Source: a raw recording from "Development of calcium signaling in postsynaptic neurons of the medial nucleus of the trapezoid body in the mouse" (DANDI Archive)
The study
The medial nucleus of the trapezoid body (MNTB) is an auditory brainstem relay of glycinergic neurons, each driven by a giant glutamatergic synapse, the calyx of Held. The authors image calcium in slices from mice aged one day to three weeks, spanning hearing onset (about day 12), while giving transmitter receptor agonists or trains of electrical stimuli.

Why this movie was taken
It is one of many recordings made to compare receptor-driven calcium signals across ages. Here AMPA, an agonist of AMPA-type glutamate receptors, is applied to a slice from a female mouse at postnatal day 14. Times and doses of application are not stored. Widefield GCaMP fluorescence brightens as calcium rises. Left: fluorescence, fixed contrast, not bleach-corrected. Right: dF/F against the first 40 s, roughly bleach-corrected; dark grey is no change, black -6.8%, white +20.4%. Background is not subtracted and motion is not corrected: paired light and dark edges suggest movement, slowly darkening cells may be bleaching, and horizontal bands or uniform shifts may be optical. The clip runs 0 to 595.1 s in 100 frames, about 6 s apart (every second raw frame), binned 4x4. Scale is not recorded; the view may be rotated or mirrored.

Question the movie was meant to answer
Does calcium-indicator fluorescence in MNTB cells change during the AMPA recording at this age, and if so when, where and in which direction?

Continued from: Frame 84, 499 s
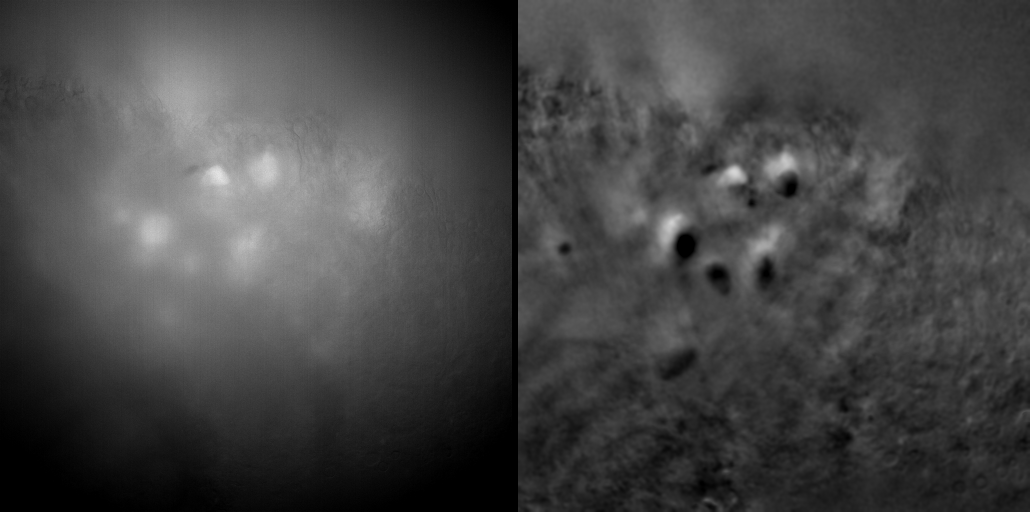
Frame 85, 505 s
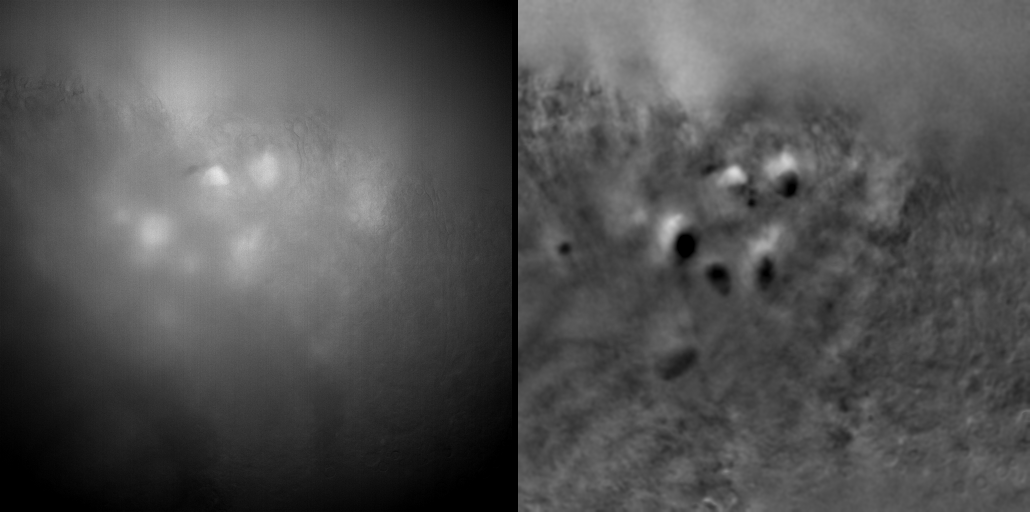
The MNTB neurons did not visibly change their calcium between 499 and 505 s. Each bright soma keeps the same pale leading and dark trailing edges, and none gains GCaMP fluorescence beyond the tissue around it, so there is still no sign of renewed AMPA receptor drive.

The areas far above and far below the cell group lighten again by about 5% within this one step, reversing the bands seen at 499 s, while tissue among the cells moves by only about 0.2%. Bleaching would not reverse like this, and a neuropil calcium rise should not be strongest where cell signal is least visible while sparing the responsive somata. The bands are therefore optical, and they barely touch the reading of the cells, which probably remain in a steady balance of calcium entry and clearance.

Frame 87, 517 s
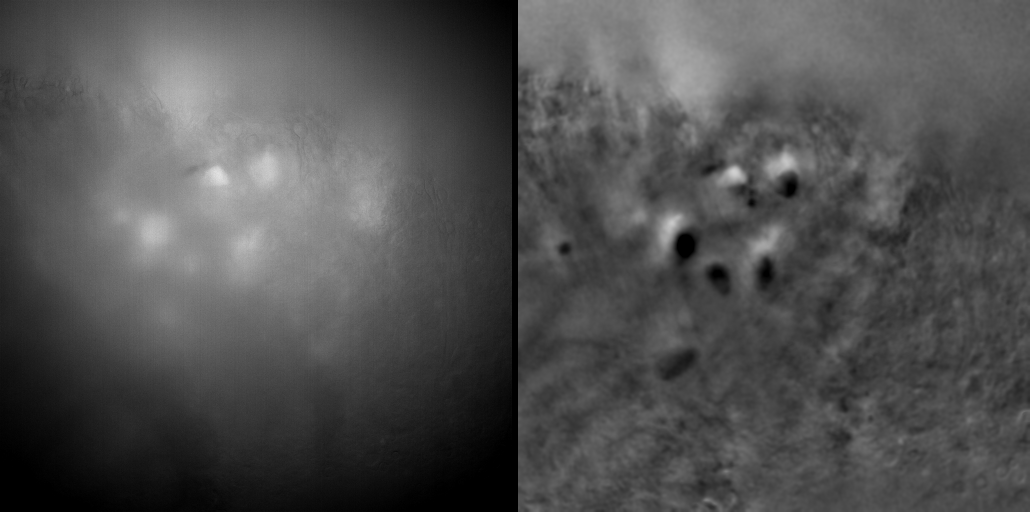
The MNTB neurons did not visibly change their calcium between 505 and 517 s. Each bright soma keeps the same pale leading and dark trailing edges, and no soma gains or loses GCaMP fluorescence separately from its surroundings, so nothing suggests renewed AMPA receptor drive. The slice also barely moves over these 12 s, which makes a sizeable calcium change hidden by drift less likely here, though one of a percent or two could still be missed.

The tissue below and beside the cell group darkens slightly again, including areas without distinct neurons. Because it again ignores cell borders, it is probably another swing in illumination rather than calcium clearance. The neurons therefore still appear to hold calcium entry and removal in balance, but the displaced, defocused somata cannot show whether that level matches the one before the response.

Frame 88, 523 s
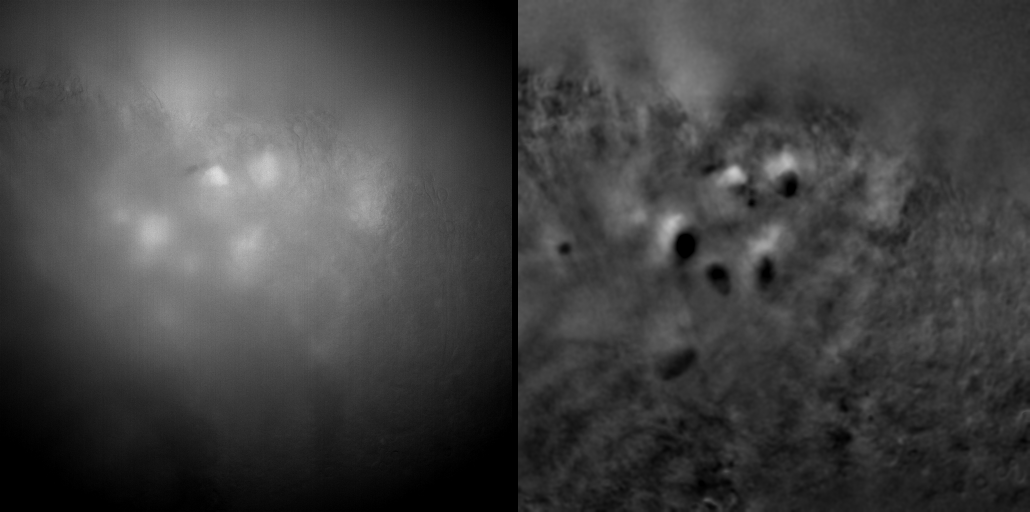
The MNTB neurons did not visibly change their calcium between 517 and 523 s. Each bright soma keeps the same pale leading and dark trailing edges in the same place, and none gains or loses GCaMP fluorescence apart from the tissue around it, so there is still no sign of renewed AMPA receptor drive.

The tissue well below the cell group and above it darkens by nearly 5% within this single 6 s step, while the tissue among the somata falls by only about half a percent. The fine texture keeps its pattern and only its level drops, so neither movement nor calcium clearance from individual cells explains it. It repeats the dip at 499 s that reversed by 505 s, again in bands equal on both sides of the group, so another optical swing is likely. The neurons probably still balance calcium entry and removal, and only a soma change well under one percent would be lost in this swing.

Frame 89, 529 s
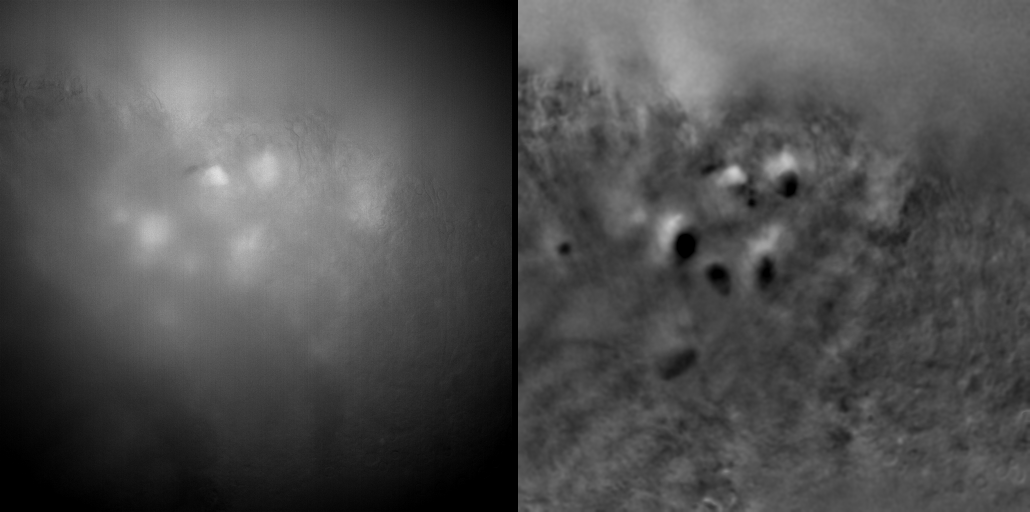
The MNTB neurons did not visibly change their calcium between 523 and 529 s. Each bright soma keeps the same pale leading and dark trailing edges in place, and none gains GCaMP fluorescence beyond its surroundings, so there is still no sign of renewed AMPA receptor drive.

The field lightens by about 5% well below the cell group and above it within this one 6 s step, and by only about a tenth of a percent among the somata, undoing the dip at 523 s. The tissue texture keeps its pattern while its level rises. A second dip and recovery of this kind makes neuropil calcium waves unlikely, since the cells that responded near 174 s take no separate part. The change mirrors itself above and below the middle of the view, which points to the timing of camera and lamp rather than to the slice or to stray light from one side. The neurons, lying mostly in the quiet middle, probably still balance calcium entry and removal.

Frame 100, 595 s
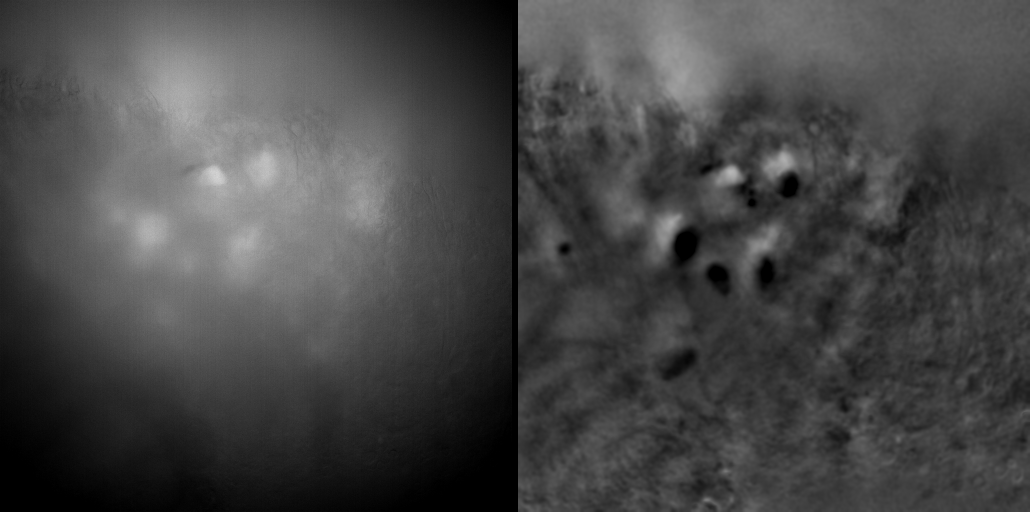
The MNTB neurons end the recording without a second shared calcium rise. From 529 to 595 s no soma gains GCaMP fluorescence; the pale leading edges dim a little and the left-hand soma's dark trailing patch widens slightly. The surrounding tissue darkens too, by a little over 1%, so continued drift and bleaching probably explain this better than further calcium clearance.

Over the whole movie, the one convincing response remains the brightening that began between 162 and 174 s, peaked in the somata near 186 s and declined over the next minutes, together with a slower glow of the surrounding tissue that peaked near 210 to 216 s. Onsets a few seconds apart in the somata and a glow that crosses the slice fit an arriving drug, so these P14 neurons probably can still raise their calcium when AMPA is applied, although fast AMPA receptor types become more abundant with age [PMC9200272]. The missing application time leaves that link unproven within this recording. The absence of later rises suggests that AMPA drive faded or the receptors stayed desensitized, while displacement and defocus prevent judging whether calcium returned fully to its starting level.

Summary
MNTB principal neurons normally receive glutamate from one calyx of Held each. Applied AMPA bypasses the calyx; AMPA receptors depolarize the cell, calcium enters, probably mainly through voltage-gated channels, and pumps, exchangers and buffers remove it. Until about 162 s the neurons showed no response, only paired edges from slice creep and slight fading. Between 168 and 174 s five somata gained GCaMP fluorescence, and near 186 s they stood roughly 40 to 60% further above their surroundings than before. The tissue around them brightened as well, more slowly, in a glow that crossed the view in roughly 15 to 20 s and peaked at about 210 to 216 s. This suggests AMPA spreading through the slice and raising calcium in visible somata first and in deeper cells or neuropil with a lag. Both signals then declined together. At 289 s the somata still kept about a quarter to a third of extra contrast; after that, sideways movement and defocus mixed with any further recovery. No second shared rise followed to 595 s. Brief 5% swings far above and below the cells, as at 499 and 523 s, were optical bands that hardly touched the tissue among the somata.

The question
Yes, it increases. GCaMP fluorescence rises in five MNTB somata between 162 and 174 s, with the upper right and two lower cells leading. The 186 s frame shows it best: pale areas fill most of the cell bodies, whereas drift alone gives balanced pale and dark edges, and tracking each moving cell gives the same rise. The surrounding tissue also rises, by roughly 7 to 10% near the cells, so more than half of each soma's raw gain is shared with it. The somata decline from about 190 s relative to their surroundings, and from about 216 s in raw fluorescence. The small outlying spot shows no clear rise of its own. The later dark patches (367, 505 and 595 s) mark places the cells have left or blurred out of, so they do not show a calcium decrease. Drug timing is not stored, but four other AMPA recordings of this dataset, from P7 to P21, begin to rise at a similar time, about 144 to 156 s, which supports a common drug application. True response size and full recovery remain unresolved.

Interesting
First, the rise lasts minutes, although AMPA receptors desensitize within milliseconds in other work. A residual current, slow drug washout or slow clearance could sustain it. I am confident in the time course to about 290 s, not in its cause. Logging drug timing, recording current alongside calcium, and adding cyclothiazide, cadmium or NASPM would separate these.

Second, the tissue glow lags the somata and sweeps across the slice. A drug front reaching neuropil and deeper cells is the likeliest reading, but glia, scattered light or a change in tissue autofluorescence could contribute; confidence in the sweep is good, in its source low. Reversing the perfusion direction, blocking with an AMPA antagonist and imaging with optical sectioning would test this.

Third, the smaller lower soma almost disappears by 505 s, after the response. Defocus is most likely, because neighbouring cells blur at the same time while another sharpens, but calcium-driven injury with loss of indicator is possible; confidence in injury is very low. Refocusing through depth, a membrane-integrity dye and a vehicle control would distinguish them.

